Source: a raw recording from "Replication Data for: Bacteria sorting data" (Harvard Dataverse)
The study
Group A Streptococcus is carried by flow through a deterministic lateral displacement (DLD) device, a microfluidic pillar array that sorts particles by effective size. The deposit holds the videos and images of bacteria inside device 1 and in batch: short clips along pillar rows, recordings at two outlets, and an outlet reservoir.

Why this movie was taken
It records objects at outlet 2 during re-sorting; a companion file covers outlet 1. The species is non-motile, so movement is passive. Whether the bacteria were alive, the strain, flow rate and µm per pixel are not recorded; 40X according to the file name. No stimulus is recorded. Single panel, no fluorescent marker: transmitted light (brightfield, inferred), static background subtracted. Mid-grey means no change; objects look dark, bright or ringed depending on focus, and cannot be told from debris with certainty. 492 frames, 40 ms apart, 20.0 to 39.6 s (second half of a 39.7 s recording). Recorded at 200 frames/s; each frame averages 3 consecutive frames of every 8. Camera text cropped, flicker and row banding removed, lightly smoothed, fixed contrast.
Question the movie was meant to answer (inferred from the record): what objects pass through outlet 2, in what shapes and groupings, and how do they move?

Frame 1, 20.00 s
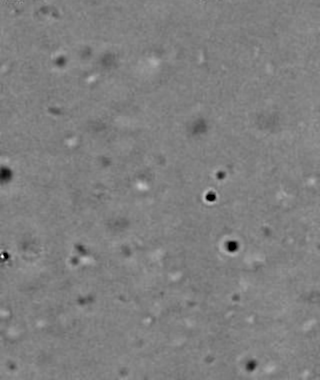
Group A Streptococcus (*S. pyogenes*) is a non-motile coccus, roughly a micrometre or slightly less across. Its cells divide in parallel planes, and because daughters often stay joined by incompletely split septal wall, a culture holds single cocci, diplococci, chains and clumps. That grouping sets the effective size the DLD array acts on: small particles follow the streamlines around the pillars, while those above a critical size are bumped sideways at each row. A chain complicates this, since its effective size depends on how it tumbles and orients in the shear. Outlet 2 therefore asks which groupings the array delivered here after re-sorting, and how flow carries them.

At this moment the outlet holds a sparse, well-dispersed suspension spread through the depth of the channel, with a few sharp, ringed bodies among many faint dark or bright ones that probably lie above or below focus. Most objects are compact and separate, as single cocci or tight pairs would be. A few are elongated or doubled, including two neighbouring dark bodies beside a bright one, and could be diplococci, short chains or chance overlaps at different depths. No long chain is evident. The largest dark bodies may be defocused cells, clumps or debris, and one frame cannot reveal motion.

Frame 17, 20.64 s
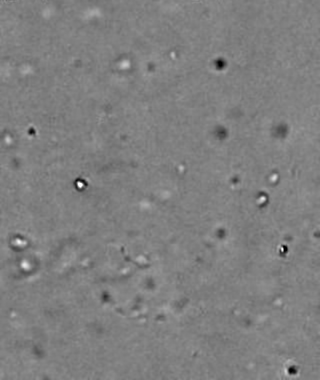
Flow is carrying the suspension through the outlet in one shared direction, as expected for a non-motile coccus. Speeds differ several-fold between neighbours, probably because they ride at different depths in flow that slows toward the walls.

Several bodies also slow as they travel. The large dark one entering upstream sharpens, briefly looks granular, then turns bright-centred with a ring; others flip likewise. These bodies are crossing the focal plane, so the contrast flip is not a cell change. Micrometre-sized cocci settle too slowly for this, so the flow probably has a vertical component, perhaps toward a slower layer; falling pump flow or focus drift could contribute.

A newly arrived two-lobed body keeps its lobes in step through focus, fitting a diplococcus. A neighbouring oblong body stays slanted without a clear tumble. A faint beaded arc nearby could be a curved chain or several separate cells, so longer groupings remain possible.

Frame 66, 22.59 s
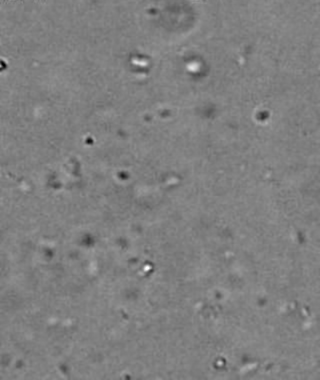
The flow is now shown to be steady and layered, because successive bodies repeat the same journey. Three large ones arrive in turn along nearby paths, each fast and dark at first, then granular and bright-centred as it slows several-fold; the first fades to a broad, faint ring. Later arrivals enter about as fast as the first, which weakens the earlier suggestion of falling pump flow or focus drift. Speed follows focus stage more than distance downstream, so passive cells are probably being carried across depth into slower fluid, perhaps near a wall.

Groupings remain mostly compact. The third large body lies lengthwise along the flow and resolves into lobes near focus, fitting a short chain or small clump, though debris is possible. A slanted, rod-like body farther to the side could be a diplococcus or short chain; it becomes ringed and blurs as it slows, so its tumbling cannot be judged. The faint beaded arc does not persist as one traceable unit, leaving a long chain unproven.

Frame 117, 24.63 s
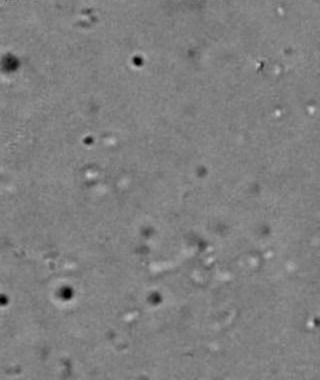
The outlet is now delivering elongated groupings along with compact ones, which strengthens the case for chains reaching outlet 2. One body travels as a single unit for over a second: it enters as a dark blur, resolves near focus into a jagged, beaded line, then becomes a bright, blurred streak while slowing about threefold. A streptococcal chain fits this well, though debris could look similar and the cells cannot be counted. Its apparent curved extension in the latest frame may be another body overlapping it.

The chain-like body stays roughly lengthwise along the flow, while a shorter slanted body nearby keeps its angle and a beaded rod lies steeply across the flow near focus. None clearly tumbles, perhaps because the observation is short compared with a shear-driven rotation, so any single effective size at the pillars remains uncertain.

Compact bodies repeat the same slowing through focus, and new dark ones arrive fast, so the layered flow persists.

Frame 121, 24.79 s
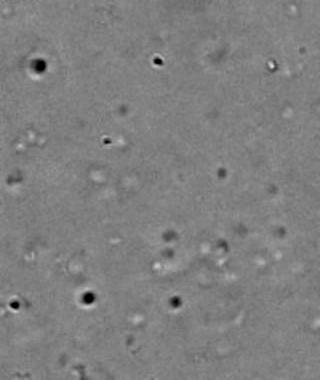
Differential flow is separating true groupings from chance overlaps. The curved extension of the chain-like body was indeed another body: it advances about three times as far as the streak and stands apart as a compact spot. A second bright spot emerges at the streak's trailing end and closes on it, so it is probably another cell passing at a different depth. Likewise, a small dark oblong body gains on its bright neighbour, as unlinked cells in faster and slower layers would.

Other units hold together. A tiny two-lobed body, aligned with the flow, travels with its lobes in step before they blur into one short streak, fitting a diplococcus. Upstream, three spots sharpen out of a faint beaded patch and move as a group, possibly a bent short chain or clump, though separate cells at one depth remain possible. Shared motion over such a short interval cannot prove attachment, whereas sliding past a neighbour argues against it.

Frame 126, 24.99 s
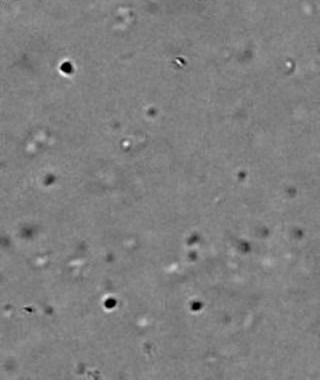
Shear between fluid layers keeps sorting apparent groupings into linked and unlinked bodies. Downstream of the inlet side, a ringed dark body shrinks to a tiny, sharp oblong and falls behind the blurred dark body ahead, which travels about half as far again, so the two are probably separate. By contrast, the three-spot group advances slowly with its spacing and bend nearly unchanged as it blurs, strengthening the case for a bent short chain or clump.

A larger granular patch near the channel side resolves into several lobes that move together, probably an aggregate of cells, though debris remains possible. Elsewhere, a dark blur sharpens into a slanted, two-lobed body fitting a diplococcus; its compact neighbour keeps pace, so equal depth could explain their shared motion.

The small dark body noted as gaining on its bright neighbour now catches it: the gap closes until their images overlap, and the body flips to bright as the neighbour fades. That supports the view that they are unlinked cells in faster and slower layers.

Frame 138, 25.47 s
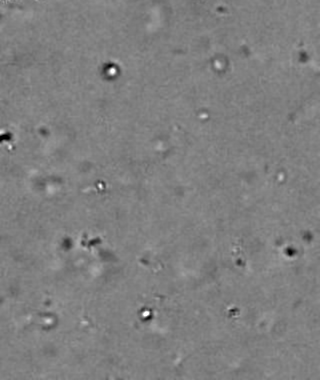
The flow delivers another multi-lobed grouping, supporting outlet 2 as a route for more than single cocci. Toward the inlet side, a broad dark blur slows by about a quarter and resolves near focus into a jagged body with one elongated arm and smaller lobes. A small clump or bent chain fits, though overlapping bodies or debris could look the same. A compact dark body behind it closes the gap, so it is probably unlinked and in a faster layer.

The tiny oblong falls further behind the body ahead, nearly doubling their separation and confirming that they are unlinked. The slanted body noted as a diplococcus now breaks into several fine beads, so it may hold more than two cells; its compact neighbour still keeps pace but stays dark, suggesting a different depth. The three-spot group fades before its linkage can be tested further, while the lobed patch near the channel side blurs but still travels as one unit.

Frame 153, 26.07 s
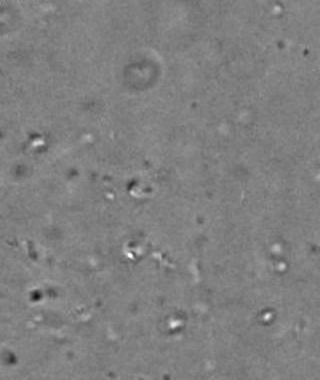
Passing bodies in different layers are now building apparent clumps that need not be attached. The compact dark body behind the jagged one catches up until their images merge, then both brighten through focus. This fits overtaking at another depth; contact is possible, but adhesion is not shown. Just ahead, a slanted dark wedge and a neighbouring lobe sharpen into a thin beaded line, then a jagged bright streak that keeps its slant. This is probably a short chain, so part of the earlier broad multi-lobed body was likely a separate unit.

To the side, faster dark bodies close on a slower bright one, so the curved cluster now seen there is probably chance overlap. The beaded body and its compact neighbour still advance nearly in step; both have turned bright and the beads have blurred, leaving attachment unresolved. Layered flow persists: a ringed body spreads to a faint ring, while another near the inlet slows and turns from dark and granular to bright.

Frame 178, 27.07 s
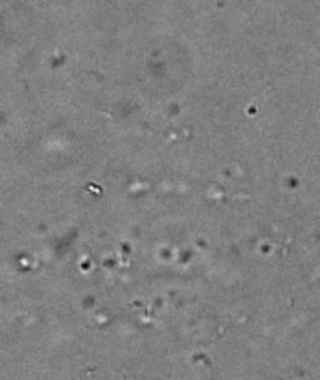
The outlet now delivers its clearest pairs: two bodies each resolve at focus into two tightly joined lobes, as two cocci held at an unsplit septum would. The first, a dark blur near the inlet side, slows about twofold and turns bright. Its blurred neighbour advances nearly half as far again, so they are not one chain. The second pair arrives later and shows two lobes before and after the contrast flip. Both pairs keep their slant through focus, so no tumbling is evident. Another fast body sharpens into a compact spot without visible lobes, as a single coccus could, though an end-on pair would look similar.

Differential flow also breaks the curved cluster into separately advancing spots, confirming chance overlap. The merged body and slanted beaded streak fade among passing objects, leaving adhesion untested. A small arched body toward the channel side keeps its bend as it travels, possibly a short chain. The faint ringed body covers only about a tenth of the fastest body's distance, consistent with strongly layered flow.

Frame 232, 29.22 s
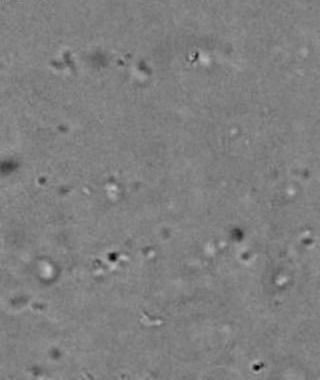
Outlet 2 still delivers compact and elongated groupings side by side. The most conspicuous arrivals are two large dark bodies that enter near mid-channel about 0.15 s apart. Each flips to bright as it slows, the second closes part of the gap, and they end as one broad bright blur. Cells or clumps overtaking at nearby depths fit this, so attachment is not shown.

One elongated body, a steeply slanted dark blur at first, can be followed through focus to a bright streak. Its speed falls about fourfold, and its slant leans over gradually toward the flow by roughly 25° without a full tumble. A diplococcus or short chain turning slowly in the flow fits, although the change of focus may account for part of the shift.

Toward the channel side, dark lobes advance together, sharpen into a beaded line and then form a thin, bent line, as a short flexed chain would; the bend may partly reflect focus. Near the opposite side, a dark body closes most of its gap on a slower, bright elongated one, so their near contact is probably overtaking. The earlier tightly joined pair and arched body slow and blur, leaving their linkage unresolved.

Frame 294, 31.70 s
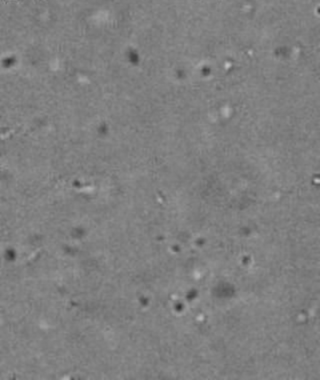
Layered flow carries one large grouping through the whole focus sequence, showing how strongly speed falls along a passive path. The dark blur entering near mid-channel resolves into joined lobes, brightens, then spreads into a faint ring. It slows about sixfold yet still travels as one unit, fitting a small clump or short chain, though debris remains possible. A compact body in a parallel stream passes through the same stages without visible lobes, as a single coccus or end-on pair would.

Later, a slanted dark body sharpens into a bent, beaded line and then two bright blurs while its speed halves. This fits a short chain, with no clear tumble.

The mid-channel cluster disperses, with one sharp spot probably moving ahead of the blurred beads, supporting overtaking. Behind it, a row of bright spots advances slowly and almost in step: one gap narrows by about a fifth while the next shows no lasting change. Separate cells at similar depths fit best, but the drift is too small to exclude a flexible link. The earlier bent line blurs into spots, leaving its linkage unresolved.

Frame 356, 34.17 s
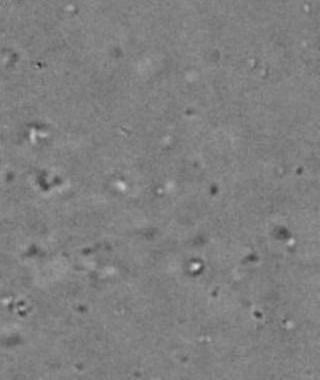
The outlet now delivers its longest chain candidate so far. Near the inlet a jagged, slightly wavy line enters lengthwise along the flow, brightens into an almost continuous streak, and reaches at least one and a half times the length of the chain-like body seen at 24.63 s. Its front keeps advancing as it fades, while a separate body, dark at first, turns bright over its tail. A long chain fits, but its rear end is never seen clear of this second body, so several cells in a row remain possible.

Layered flow also keeps carrying bodies along shared paths. Two dark bodies near mid-channel follow almost the same route about 0.8 s apart; each sharpens, flips from dark to bright and slows at least twofold, so the slowing reflects position in the flow rather than individual properties. Behind them, two arched dark bodies become bright beaded streaks while advancing nearly in step, each possibly a short chain. Farther downstream, a broad dark body steadily closes on a slower small one that turns bright, probably overtaking at a different depth.

New arrivals near the inlet include a branched, jagged body that moves slowly and turns into a bright, right-angled form, possibly a bent chain or clump, and a dark, multi-lobed grouping whose linkage cannot yet be tested.

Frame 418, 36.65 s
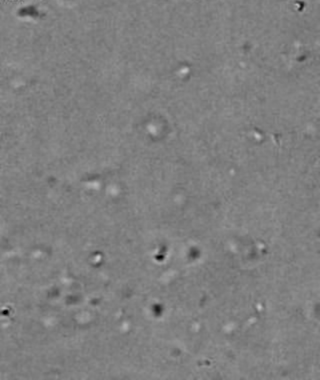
The flow now tests the multi-lobed grouping left open earlier. It resolves into a cluster of many fine beads, turns into several bright lobes, then spreads into a faint glow, slowing about threefold yet travelling as one unit. An aggregate of cocci or entangled short chains fits best, though debris remains possible. A second lobed group toward the channel side behaves similarly. The right-angled body blurs before its shape can be tested.

An elongated dark body nearer mid-channel sharpens into a row of beads along the flow, as a short chain would; a compact body behind gains on it, so the two are probably unlinked. A slanted two-lobed body becomes a bright beaded streak without clear tumbling, fitting a diplococcus or short chain.

Conversely, one two-lobed body opens into a bright spot and a thin line whose gap keeps widening, so it was probably two separate bodies. Outlet 2 thus still carries mixed groupings, and apparent pairs need tracking.

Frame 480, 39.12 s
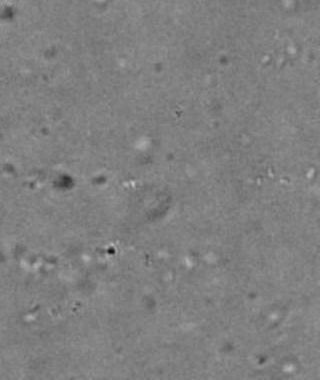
Fast layers still feed large groupings into the outlet, and one allows an unusually clear reading of orientation. A dark body arrives from the inlet side, resolves into two unequal, joined lobes, becomes a bright ringed bar and fades to a faint oval. It slows about fourfold over some 1.6 s, yet its oblique slant barely changes before the outline blurs. A small clump or short chain fits, though its unusual size and contrast keep debris possible. Low local shear or long pauses between rotations could explain the kept slant. The shear inferred here also acts through the depth, so a rotation could occur largely out of view, as a change of apparent length that focus blur would hide. The array itself may orient bodies differently.

The jagged body entering closer to the channel side opens into beads, then a bright streak lengthwise along the flow, slowing about threefold as a short chain would. Farther downstream, a loose row of spots moves nearly in step while turning from dark to bright. Shared depth could explain that without attachment. Outlet 2 still carries mixed shapes, but linkage in these loose rows remains unresolved.

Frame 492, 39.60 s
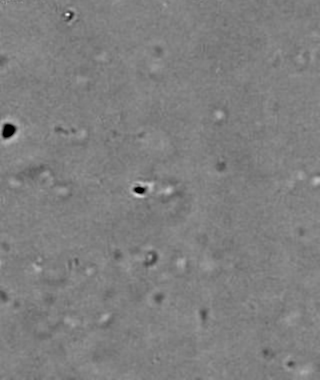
Differential flow is still making neighbours meet, and the recording ends with one more near contact that need not be attachment. The large dark blur near mid-channel sharpens into a compact, haloed body and slows by about 40%. It still advances roughly twice as far as the bright spots ahead, so it is probably overtaking unlinked bodies. The blur in the inlet-side corner slows similarly and becomes bright-centred, while a small compact body turns from dark to ringed with little loss of speed, so the slowing varies between paths.

A beaded row emerging behind them stays lengthwise along the flow. It could be a short chain, though the brighter spot at its leading end may be a separate cell at another depth.

The last arrival is unusually large, dark and sharp-edged; a dense clump or debris fits equally well. Outlet 2 thus carries compact and elongated bodies to the end. The companion recording of outlet 1 shows many small bodies and far fewer large ones, so the array probably sends the larger objects here, although the two recordings are not matched in scale, focus or flow.

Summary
*S. pyogenes* cannot swim, so flow alone carries its cells, and incompletely split septa are known to leave cocci as singles, pairs, chains or clumps. Outlet 2 carried a sparse mixture of bodies fitting these forms throughout. All moved in one direction, at speeds differing several-fold (20.64 s), along paths fanning from nearly straight on one side to about 13° off on the channel side. Successive large bodies repeated one journey, entering fast and dark, then slowing and turning bright-centred through focus (22.59 s); almost every body followed long enough slowed, typically about twofold. Passive transport across depth into slower layers, probably near a wall, explains this best. A chain-like beaded body crossed at 24.63 s, two tightly joined pairs resolved around 27.07 s, and the longest chain candidate entered at about 31.9 s. Shear between layers also exposed false groupings: a curved "extension" proved a separate body at 24.79 s, and a curved cluster scattered by 27.07 s. A lobed cluster passed as one unit from 34.2 to 35.4 s. Most elongated bodies kept their slant, including one followed for about 1.6 s to 39.12 s; one leaned about 25° toward the flow by 29.22 s. Mixed shapes still arrived at 39.60 s.

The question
The movie answers this partly. Outlet 2 passes mostly compact bodies fitting single cocci or pairs (20.00 s), with fewer that fit diplococci (27.07 s), short chains (24.63, 31.70 s) and clumps (34.2 to 35.4 s). No long chain was proven. Their passive, one-way movement in layers of different speed is clear, as is slowing through focus (22.59, 31.70 s), and no full tumble was seen. Identity is uncertain because debris can look alike, cells cannot be counted in blurred bodies, and overtaking creates false groups (26.07 s). In the companion outlet 1 movie, large dark bodies are about nine times rarer per frame and small bodies more numerous, so larger objects were probably displaced toward outlet 2. Scale, focus and flow are not matched between the two, and neither movie shows which of the large bodies are chains.

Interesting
1. Elongated bodies mostly kept their orientation while slowing two- to four-fold, and one leaned slowly toward the flow. Local shear may be weak, or chains may pause between rotations; shear through the depth could also turn them out of the image plane, where focus blur hides it. That no full in-plane turn occurred is fairly secure; absence of tumbling is not. Three-dimensional tracking at known shear rates, in the outlet and between pillars, would test it.

2. Some chain-like bodies looked bent, and one arched body kept its bend while travelling (27.07 s). Septal links may hold a fixed curve or flex under flow. Confidence is low, since focus and overlap can mimic bends. Septum-stained chains could be imaged in controlled shear with three-dimensional tracking.

3. Large lobed bodies reached outlet 2 intact, as at 34.2 to 35.4 s, and were scarcer at outlet 1. Clumps may be displaced whole by the array or form after it. That they travelled as units is moderately sure; that they are bacterial is less so. Comparing membrane- and DNA-stained samples from inlet, array and both outlets, with and without gentle dispersal, would separate these origins from debris.

